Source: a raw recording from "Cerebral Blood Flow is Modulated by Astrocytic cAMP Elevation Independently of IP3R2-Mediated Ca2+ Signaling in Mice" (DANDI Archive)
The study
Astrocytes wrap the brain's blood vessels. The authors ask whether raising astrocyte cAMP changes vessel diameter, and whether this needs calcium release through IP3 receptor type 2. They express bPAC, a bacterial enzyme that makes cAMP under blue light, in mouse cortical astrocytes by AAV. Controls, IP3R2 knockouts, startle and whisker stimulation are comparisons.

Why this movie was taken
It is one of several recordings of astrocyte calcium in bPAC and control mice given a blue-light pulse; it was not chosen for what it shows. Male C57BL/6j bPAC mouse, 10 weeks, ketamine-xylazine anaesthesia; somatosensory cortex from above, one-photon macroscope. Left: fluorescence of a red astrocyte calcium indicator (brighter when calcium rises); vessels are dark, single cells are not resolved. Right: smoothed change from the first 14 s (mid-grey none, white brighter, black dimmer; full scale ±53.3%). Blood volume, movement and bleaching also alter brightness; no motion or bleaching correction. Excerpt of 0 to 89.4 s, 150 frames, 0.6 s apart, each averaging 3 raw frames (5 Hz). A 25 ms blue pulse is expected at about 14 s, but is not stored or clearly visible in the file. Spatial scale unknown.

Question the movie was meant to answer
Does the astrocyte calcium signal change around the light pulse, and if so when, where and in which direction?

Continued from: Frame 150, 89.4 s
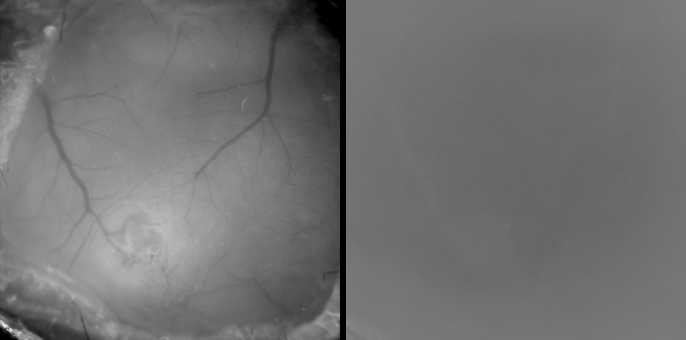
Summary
Astrocytes ensheathe cortical vessels. In other work, Gq-coupled receptors raise their calcium through IP3 and IP3R2; here bPAC should let light make cAMP directly inside them. The movie reports the summed calcium signal of many unresolved astrocytes. They were quiet from 0 to 15 s. From about 15.6 s their calcium rose broadly and in place, strongest beside the mottled patch. Half-rise times across the window differed by well under 1 s, so many cells probably responded in parallel rather than passing on a wave. The strongest area reached about 50% above baseline at 18.6 s, then exceeded the 53% display ceiling. The signal peaked at 21.0 to 21.6 s and returned to baseline by 30 to 32 s, probably as release ended and pumps cleared the load. It then dipped, to about 11% below baseline at 44 to 47 s where the rise was strongest, and stayed low to 89.4 s without a second rise. The large surface vessels kept their width to within about 2%. A straight-edged bright strip far from the patch appears at the same place in other mice, so it is probably optical, not a second responding area.

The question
Yes: the astrocyte calcium signal rises once, beginning 1 to 2 s after the expected pulse. The 15.6 to 21.0 s frames show the rise, which is broad but strongest beside the mottled patch; 21.6 to 32.4 s show its fall. Afterwards the signal is lower than before the pulse (38.4 to 89.4 s), but bleaching or blood volume could contribute, so a lasting calcium decrease is not shown. The movie answers when, where and in which direction clearly for the rise, though clipping hides its true peak, and only partly for the dip. The companion recordings help: all four from bPAC mice, including one of this mouse, show a similar but smaller rise, while the one control examined shows none, only a slow steady dimming of about 4%. That supports dependence on bPAC. One control is not a group, the pulse time is not recorded, and nothing here tests IP3R2.

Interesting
1. The last tissue to return to baseline (30 to 32 s) was the flank beyond the patch, which had risen only moderately; the strongest responders returned 1 to 2 s earlier. Longer cAMP drive or slower pumps there may prolong the signal. Fairly sure of the timing, unsure of the cause; blood absorption could differ by region. Test by mapping bPAC expression and light delivery, with a cAMP sensor and haemoglobin imaging.

2. The dip mirrored the rise: deepest where astrocytes had responded most, closely so at 49.8 s and still detectably at the end, easing by about 1 point in the strongest area. Across the five bPAC recordings, larger rises also had deeper dips at 38.4 s. Strong responders may fall below resting calcium while stores refill, but extra blood or faster bleaching of bright indicator would look alike. Sure of the pattern, low confidence in the cause. Test with a calcium-insensitive reference, haemoglobin imaging and a store-calcium sensor.

3. The mottled patch responded weakly and slightly late despite bright surroundings. Astrocytes there may be damaged or reactive, perhaps from virus injection, or their signal diluted by blood or background fluorescence. Fairly sure of the weak response, unsure of the reason. Test with two-photon imaging and histology for GFAP, bPAC and the indicator.

